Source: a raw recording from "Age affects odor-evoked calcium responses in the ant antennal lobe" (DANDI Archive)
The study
The authors image calcium in the antennal lobe of living clonal raider ants (Ooceraea biroi) given general odorants, alarm pheromones or paraffin oil solvent, to ask whether odour coding differs between ants about two weeks old (nurse-like) and about two months old (forager-like).

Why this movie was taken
It is one of many recordings in that comparison, not chosen for what it shows, and may be uneventful. A 61-day-old clonal line B worker (ie1-DsRed, ObirOrco-QF2, 15xQUAS-GCaMP6s) gets 3% propionic acid, a general odorant, triggered from 2.4 to 7.4 s. GCaMP6s reports calcium in Orco-positive olfactory sensory axons in the glomeruli. Two-photon, right antennal lobe; up is lateral, right is anterior. Top row: mean of 4 planes 25-70 µm deep; bottom: 4 planes 85-130 µm deep. Left: fluorescence; right: dF/F against the first 3 volumes (dark grey none, brighter a rise, black a fall). 40 volumes, 1.21 s apart, 0-47.18 s; 0.385 µm per pixel. Only 8 of 33 planes are used, so other glomeruli are missed. Planes are aligned in x and y only: depth shifts can cause flicker or mottling, and bleaching slow dimming.

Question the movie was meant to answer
Does calcium in the antennal lobe change around the odour presentation, and if so where, when and in which direction?

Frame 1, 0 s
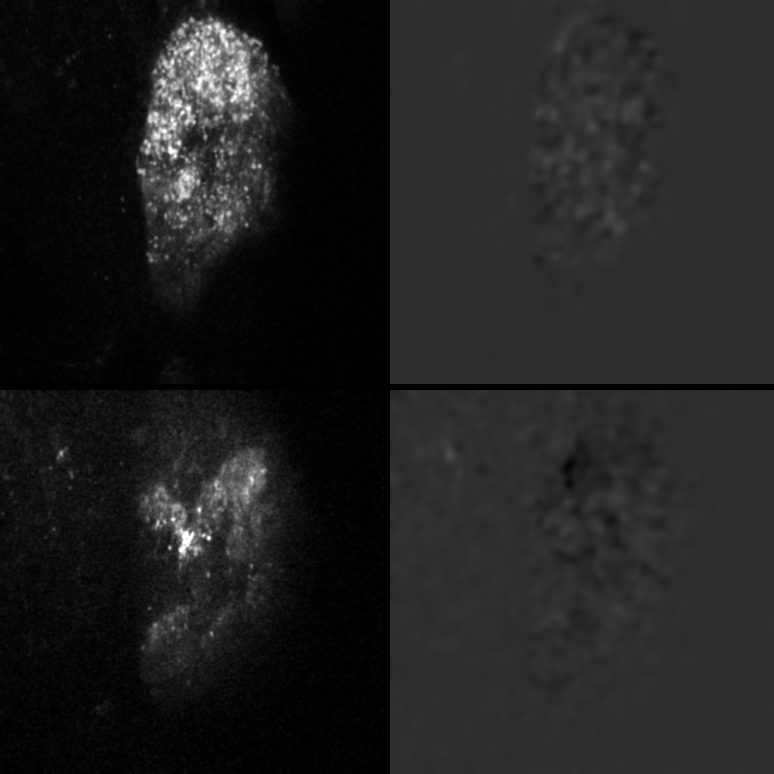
The right antennal lobe of this forager-aged ant is at rest, about two seconds before odour arrives. Olfactory sensory neurons in the antenna send axons here and, as in other insects, those expressing the same receptor generally converge on one glomerulus, where they synapse onto projection neurons and local interneurons. Odorant binding opens receptor-Orco channels; the resulting spikes admit calcium at the axon terminals, and GCaMP6s brightens. The signal therefore reports sensory input to the lobe, not its output.

Resting GCaMP6s already outlines the axon terminals. In the shallower planes they fill a densely speckled oval, brightest laterally and fading medially; in the deeper planes they form separate patches around an intense central cluster, possibly bundled axons or terminals rich in indicator. These differences may reflect axon density, expression, resting calcium or optical depth, so brightness alone does not mean activity.

dF/F is near zero at both depths, with fine mottling and a small dark spot in the deep lateral region, probably noise or slight depth movement. Because this volume belongs to the baseline, little change is expected. Propionic acid will now test whether particular glomeruli are recruited, suppressed or left silent; some acids are detected largely through Orco-independent ionotropic receptors in other insects, so a weak response here is possible.

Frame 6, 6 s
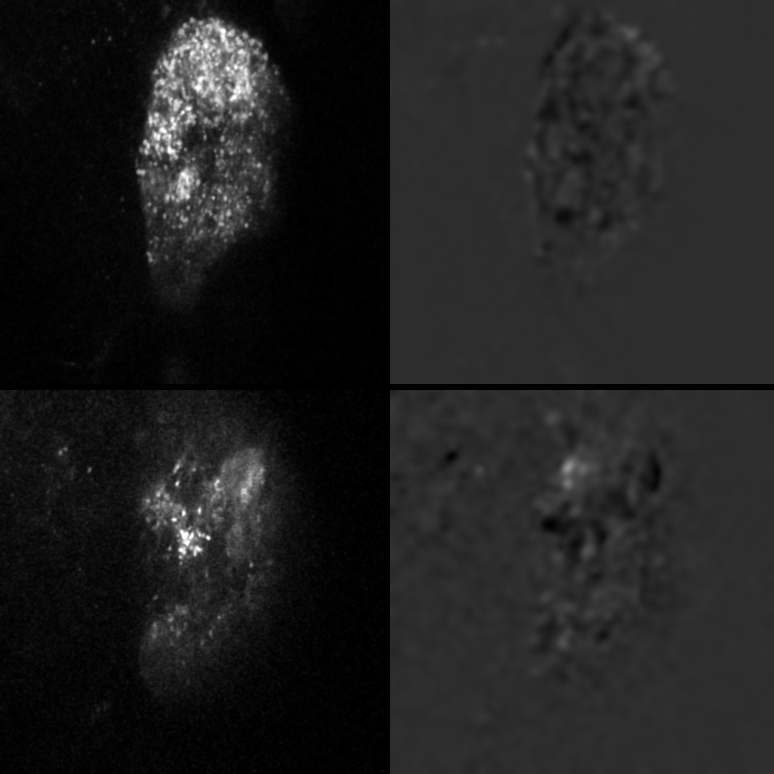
About 3.6 s into the propionic acid pulse, the sampled Orco-positive axons show no convincing odour-evoked calcium rise. In the shallow terminals dF/F stays finely mottled and slightly negative, with no glomerulus-sized area clearly brightening. In the deep medial patch a faint rise of about 10% appears at 5 s but is gone by 6 s, too brief for a sustained response.

The deep lobe changes more, but probably through tissue movement. At 6 s a lateral spot brightens, while the tissue just medial to it and the edge of the anterior-lateral patch darken. The same spot was dark at 0 s, faintly bright at 2 s before odour, then near baseline at 4 and 5 s. Streaks resembling axons also sharpen there as neighbouring patches fade, as if a depth shift brought different fibres into the sampled planes. This supports the earlier suspicion of depth movement, though a small local response hidden beneath it cannot be excluded.

GCaMP6s normally rises within about a second of strong firing, so strong input here should already show unless odour arrives late. Receptors for this acid may instead be weakly driven, Orco-independent, or feed unsampled glomeruli.

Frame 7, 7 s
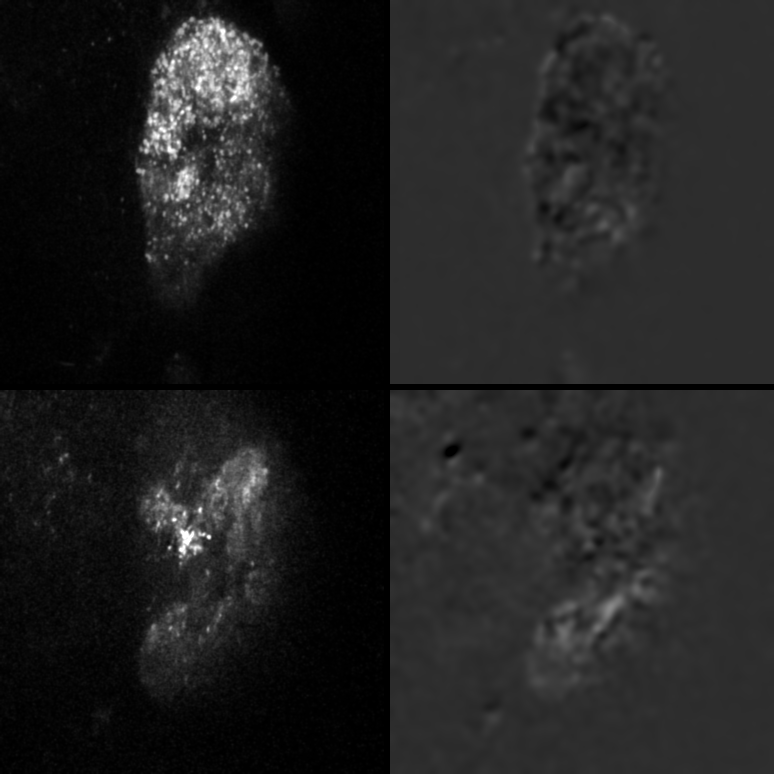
Near the end of the propionic acid pulse, axon terminals in the medial part of the deep lobe brighten, the clearest change so far that could fit odour-driven calcium entry, though movement explains it at least as well. A faint rise of roughly 10% spans the medial patch, where a briefer one came and went at 5 s, with stronger streaks of about 35-45% along the fibres running anterolaterally from it; shallow terminals at the anterior-medial end also brighten slightly, while the rest stay mottled and mildly negative.

The lateral spot that was bright at 6 s has gone within one volume. GCaMP6s usually decays more slowly after strong firing, so this supports the earlier reading of movement. The margin of the anterior-lateral patch has also flipped from dark to bright, as expected if tissue shifts back through the sampled depths.

The medial rise is streaky rather than filling a glomerulus evenly, so the same shift may have brought brighter fibres into view. A genuine response should persist over the next few volumes and decay smoothly.

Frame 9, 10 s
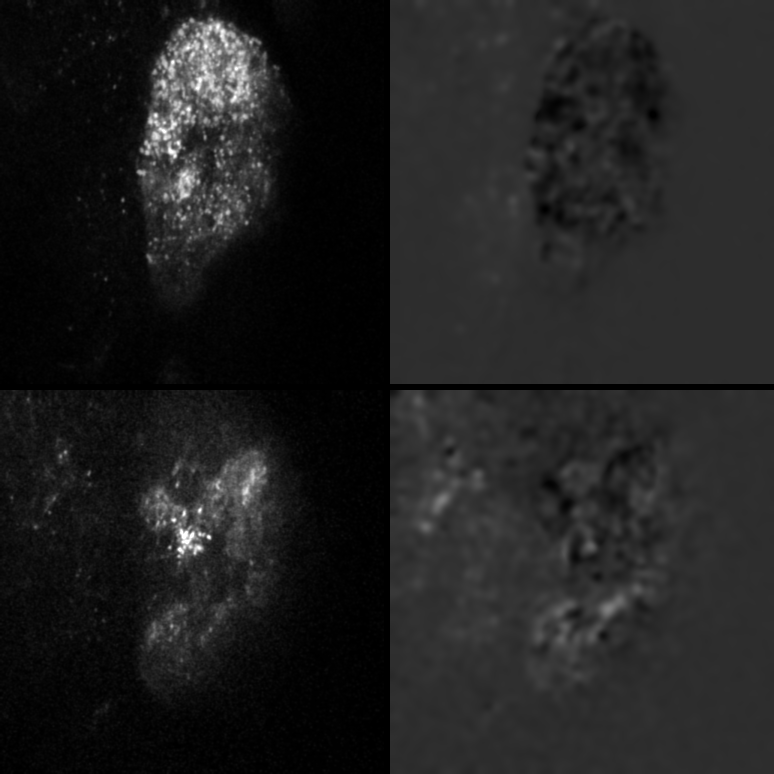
The medial axon terminals of the deep lobe keep their modest rise through 8 and 10 s, weakening only slightly after the pulse ends at 7.4 s. Persistence keeps a slow calcium response possible, but the rise is still streaked with dark gaps, and a lasting depth shift would persist too.

That shift now has stronger support. Speckles and fibres posterior to the lobe brighten at 8 s and stay bright at 10 s, clearly in the deep planes and faintly in the shallow ones, as if different tissue had entered the sampled planes. The anterior-lateral patch gains paired dark and bright edges, typical of displacement.

In the shallow lobe, a compact terminal patch brightens faintly at 7 s and more at 8 s but is lost by 10 s, perhaps a brief response or motion. Most shallow terminals are darker by 10 s. Movement or bleaching probably contributes; odour-driven suppression cannot be excluded, but the patchy loss does not single out a glomerulus.

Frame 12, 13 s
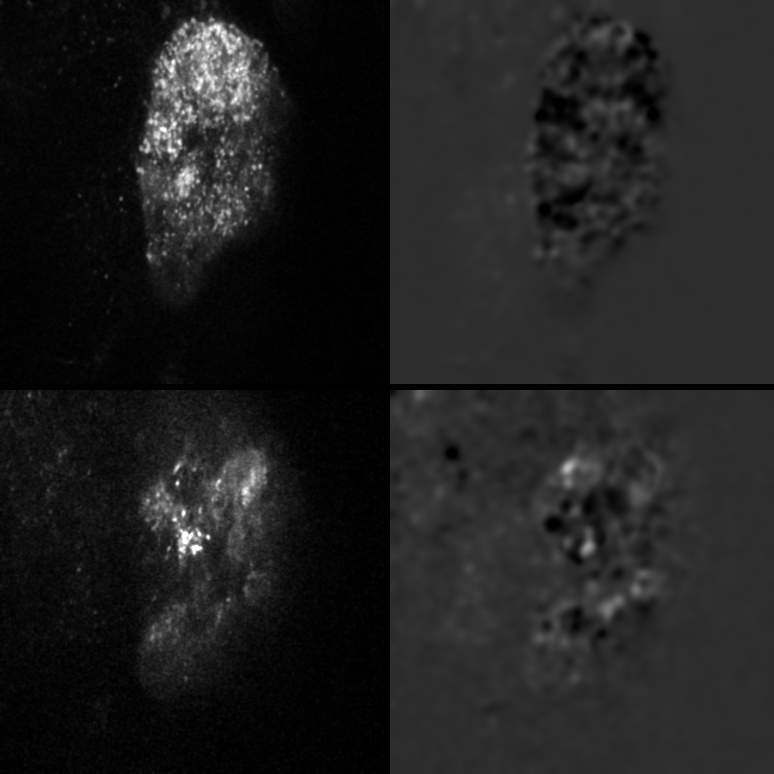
The deep axon terminals fail the test of smooth calcium decay. The medial rise drops sharply at 11 s, partly returns at 12 s, and by 13 s is broken into bright streaks among new dark holes. GCaMP6s in terminals recovering from one odour pulse should decline steadily, so the case for a slow response is now weaker.

Further depth movement explains more. The fibres posterior to the lobe lose their brightness as the lateral deep spot rises at 11 s, dips at 12 s and peaks at 13 s, about 6 s after the pulse. Sharply outlined fibres appear at that spot while tissue just medial to it darkens, much as at 6 s, so the same fibres may be re-entering the sampled planes. A late or spontaneous calcium event there cannot be ruled out.

Shallow terminals darken more coarsely, still without a clear glomerular outline; displacement, perhaps with bleaching, is likelier than suppression. No convincing propionic acid response has emerged.

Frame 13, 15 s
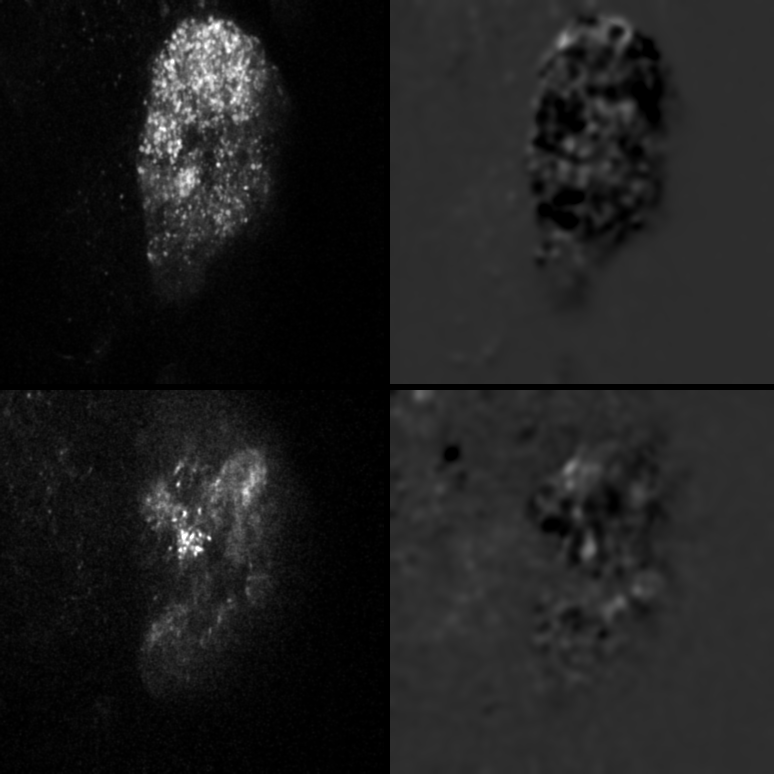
About 7 s after the propionic acid pulse ended, the Orco-positive axons still show no coherent calcium response, and the lobe is probably still moving. The shallow terminals darken further in one volume, most along the anterior and medial margins, while the posterolateral rim brightens. Opposite changes at opposing edges fit tissue sliding or tilting through the sampled planes better than odour-driven suppression, which should respect glomerular outlines. Bleaching may add to the loss but would not change so patchily or brighten one rim.

In the deep lobe, the lateral spot weakens and spreads rather than vanishing as it did after 6 s. A decaying calcium event would look similar, but its fibres also change pattern and the tissue medial to it stays dark, so movement remains likelier. The medial streaks mostly fade to mottling. A small rounded terminal field anterior to them stays mildly bright, possibly a glomerulus newly in focus; a weak, late response there is not excluded.

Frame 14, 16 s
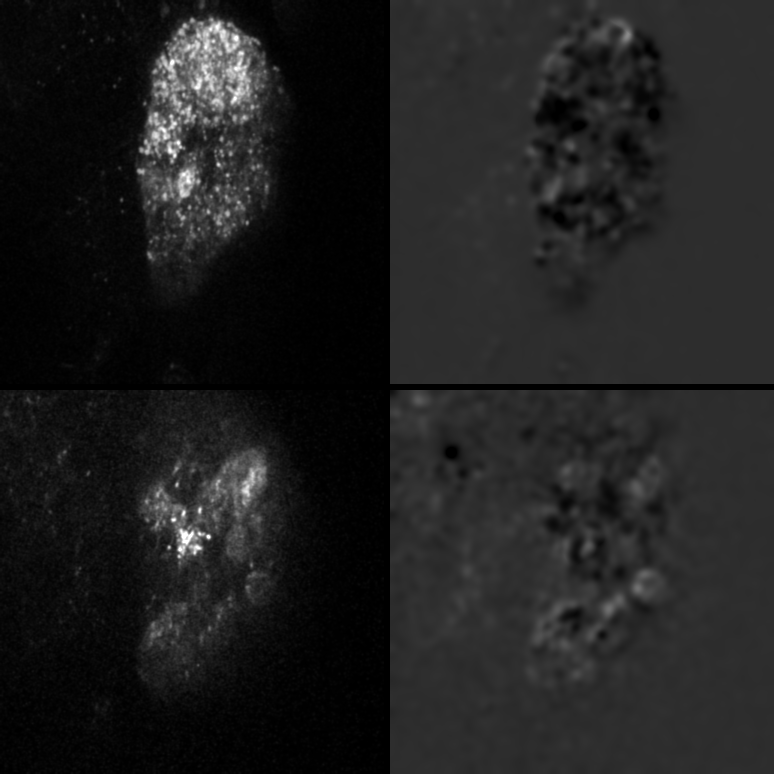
The deep lobe has probably shifted again, bringing several glomeruli into clearer section about 8 s after the propionic acid pulse ended. The small rounded terminal field brightens further, now as a ring with a dimmer centre, and gains a distinct outline in the resting fluorescence. In honeybees some sensory axons branch mainly in the outer part of each glomerulus (PMC4148592), so a plane cutting through its middle would give such a ring. Calcium entering those terminals would brighten the same rind, so a late response remains possible.

Movement is favoured because the change is shared: the medial and anterior-lateral patches also brighten, the former around dark gaps, while the lateral spot fades and the dark hole medial to it fills in. In the shallow lobe, dim terminals just posterior to the brightest resting patch rise from slightly below baseline to about 13% above it as that patch takes on a ringed look, and the posterolateral rim loses its brightness. The anterior margin partly recovers, arguing against bleaching as the main cause of its loss.

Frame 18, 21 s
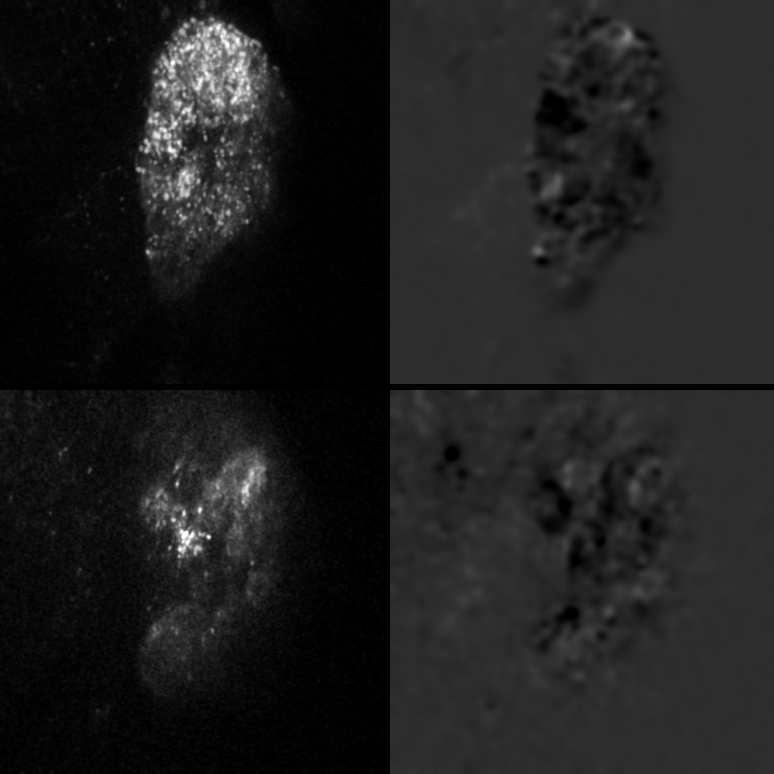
The small rounded terminal field in the deep lobe loses most of its rise, weakening the case for a late propionic acid response. Its ring dims at 17 s, recovers at 18 and 19 s, then nearly disappears by 21 s. The medial terminals also dip at 17 s and partly recover at 18 s, so the two areas probably share a movement; a single calcium transient should not fall and rebound this way, although repeated spontaneous activity could.

By 21 s the medial terminals form a smoother, clearly rounded field, probably a glomerulus cut at another depth, with no overall rise in dF/F. The terminals around the central cluster also turn from partly bright to mostly dark in the last volume.

In the shallow lobe, the compact group of terminals just posterior to the brightest resting patch stays about 15-25% above baseline from 17 to 21 s, so its rise is lasting rather than a flicker; slow calcium entry or a slow depth drift could each sustain it. A patch farther lateral along the posterior side stays dark from 16 to 21 s. Reduced calcium there is possible, but lasting displacement is likelier given the movement elsewhere and its timing, well after the odour.

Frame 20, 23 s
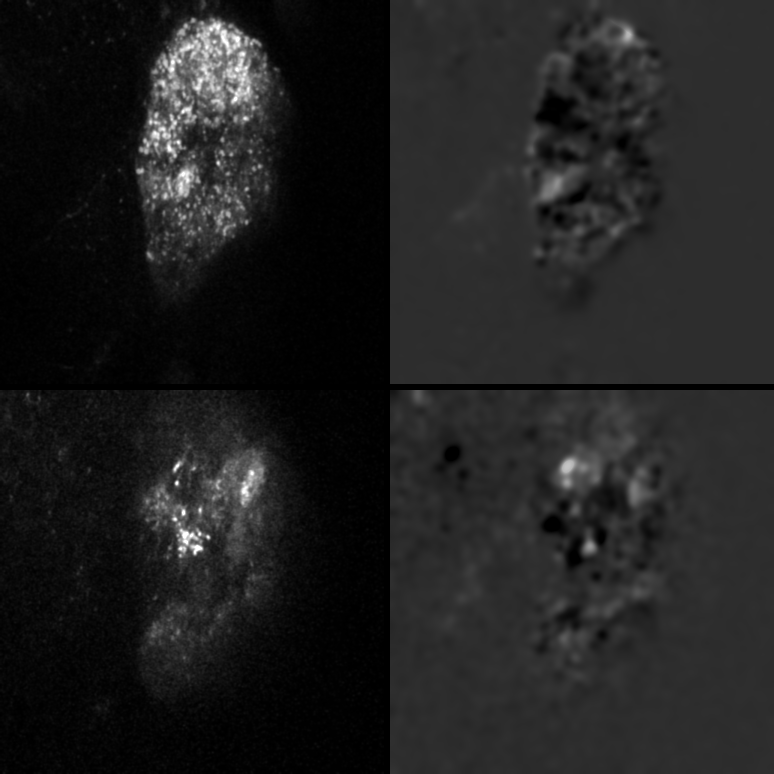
The deep lobe has probably swung back to a depth it occupied earlier, about 15 s after the propionic acid pulse ended. The lateral spot jumps within one volume at 22 s and stays bright at 23 s, its third clear rise after those at 6 and 13 s. Each time, fibres sharpen there while tissue just medial to them darkens. Because two of the three rises came well after the odour, the 6 s rise is weaker evidence for a response. Repeated tissue movement, perhaps from muscle or haemolymph pumping, explains this best, though spontaneous calcium events in those axons remain possible.

Other structures change together, as displacement predicts: the central cluster gains paired bright and dark points, and the rounded medial field loses its outline. In the shallow lobe, the compact terminals just posterior to the brightest resting patch climb further, to nearly 40% above baseline by 23 s, and the anteromedial margin recovers from dark. The posterior patch stays dark, so lasting displacement or lowered calcium there is still unresolved.

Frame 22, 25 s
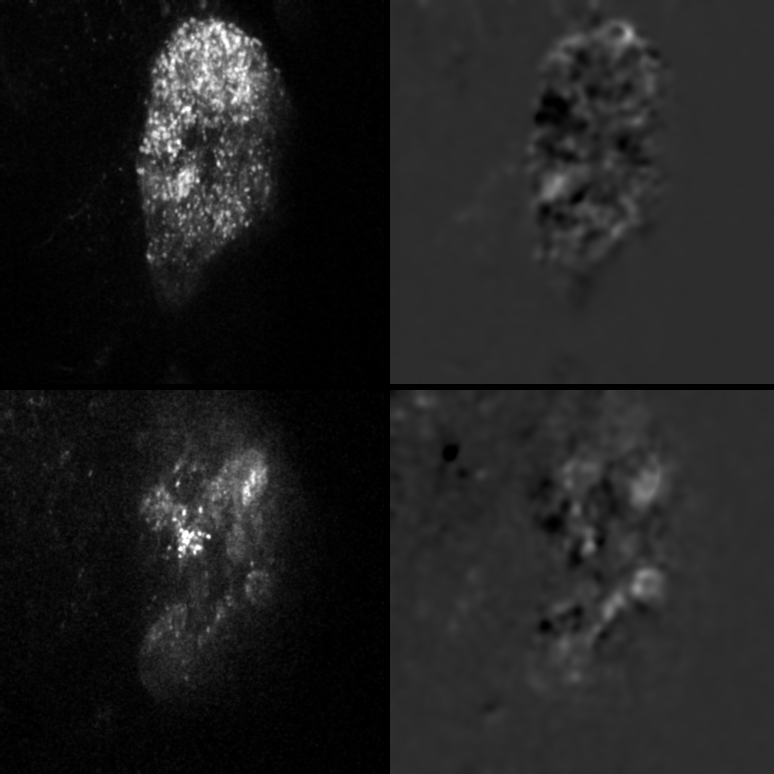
The deep lobe has probably shifted back to the depth it held at 16 s, since the same set of structures returns together. The lateral spot stays bright at 24 s, then loses most of its rise within one volume by 25 s, while the dark patches medial to it shrink. In that same step the small rounded terminal field brightens again as a ring with a dimmer centre, a beaded line of probable axons appears between it and the medial glomerulus, and the anterior-lateral patch brightens. Ring and patch outlines also sharpen in resting fluorescence.

This repeated exchange weakens the case for spontaneous calcium events, which would have to switch on and off in opposite groups of axons at once; tissue moving between two depths explains it more simply. The ring's return about 18 s after the pulse makes its 16 s rise poor evidence for a propionic acid response. The shallow terminals barely change; their posterior patch stays dark and unresolved.

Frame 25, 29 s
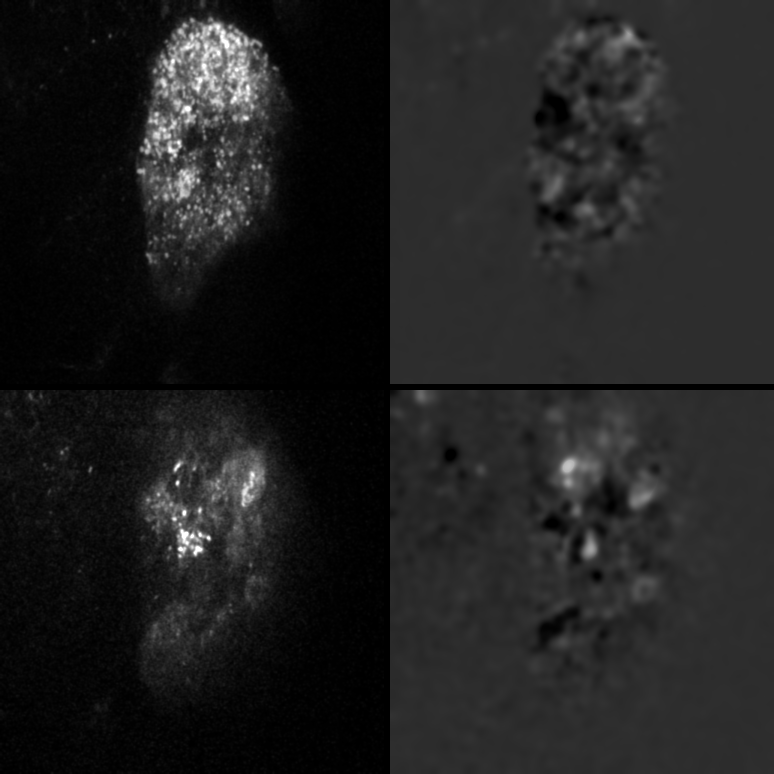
The deep lobe probably holds one depth until 28 s, then swings back to the other within a single volume, more than 20 s after the propionic acid pulse. The ringed terminal field, the line of probable axons beside it and the anterior-lateral patch stay bright through 27 and 28 s, while the medial glomerulus shows a faint, even rise. By 29 s the line and medial rise are nearly gone and the ring is faint. The lateral spot jumps at the same step, with fibres sharpening there and tissue just medial to it darkening.

This is the lateral spot's fourth rise, after about 6, 13 and 22 s. Spacing of roughly 7-9 s suggests a slow internal rhythm, perhaps gut or muscle contraction, rather than odour drive, though rhythmic axon activity is not excluded. The shallow compact patch also dims and loses its ring, so movement probably reaches there too; yet it brightened with the lateral spot at 23 s, so the two depths are not tightly coupled. The posterior shallow patch stays dark throughout.

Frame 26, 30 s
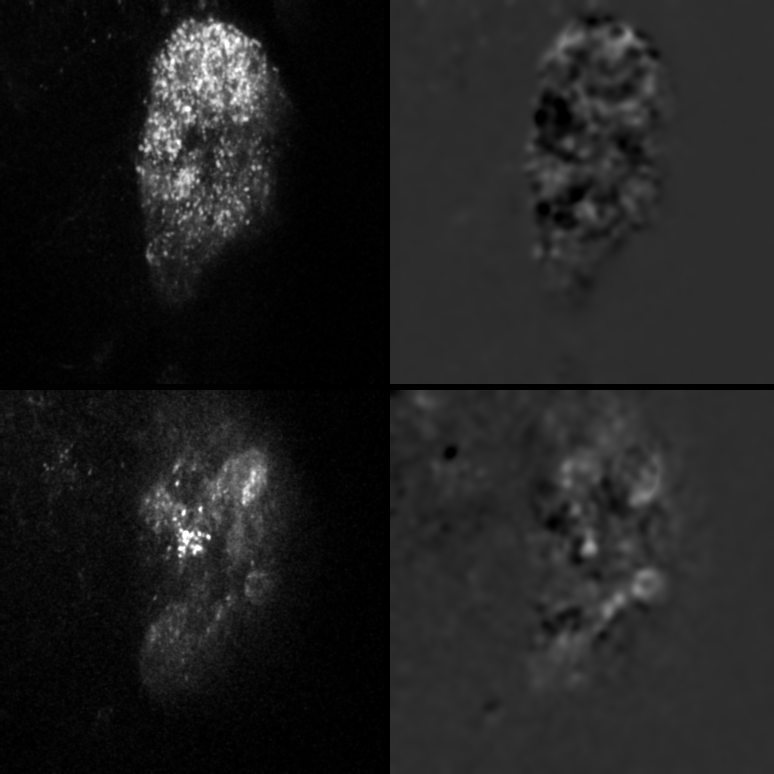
The deep lobe probably swings straight back to its other depth, about 23 s after the propionic acid pulse. The ringed terminal field and the beaded line of probable axons return together within one volume, the medial glomerulus regains its faint, even rise, and the fibres at the lateral spot lose their sharpness and most of their brightness. This is the set seen at 16, 25 and 28 s, so it adds to the evidence for displacement over odour-driven calcium. The anterior-lateral patch now brightens as a curved rim, probably because its glomerulus is cut at a new level. The central cluster's bright point stays, so the reversal is incomplete.

This excursion lasted only about one volume, so movement may be faster than the sampling; the 7-9 s rhythm I suggested could be partly a sampling artefact.

Shallow terminals brighten at the posterolateral rim as the posterior dark patch enlarges, which favours tilt or displacement there over odour-driven suppression.

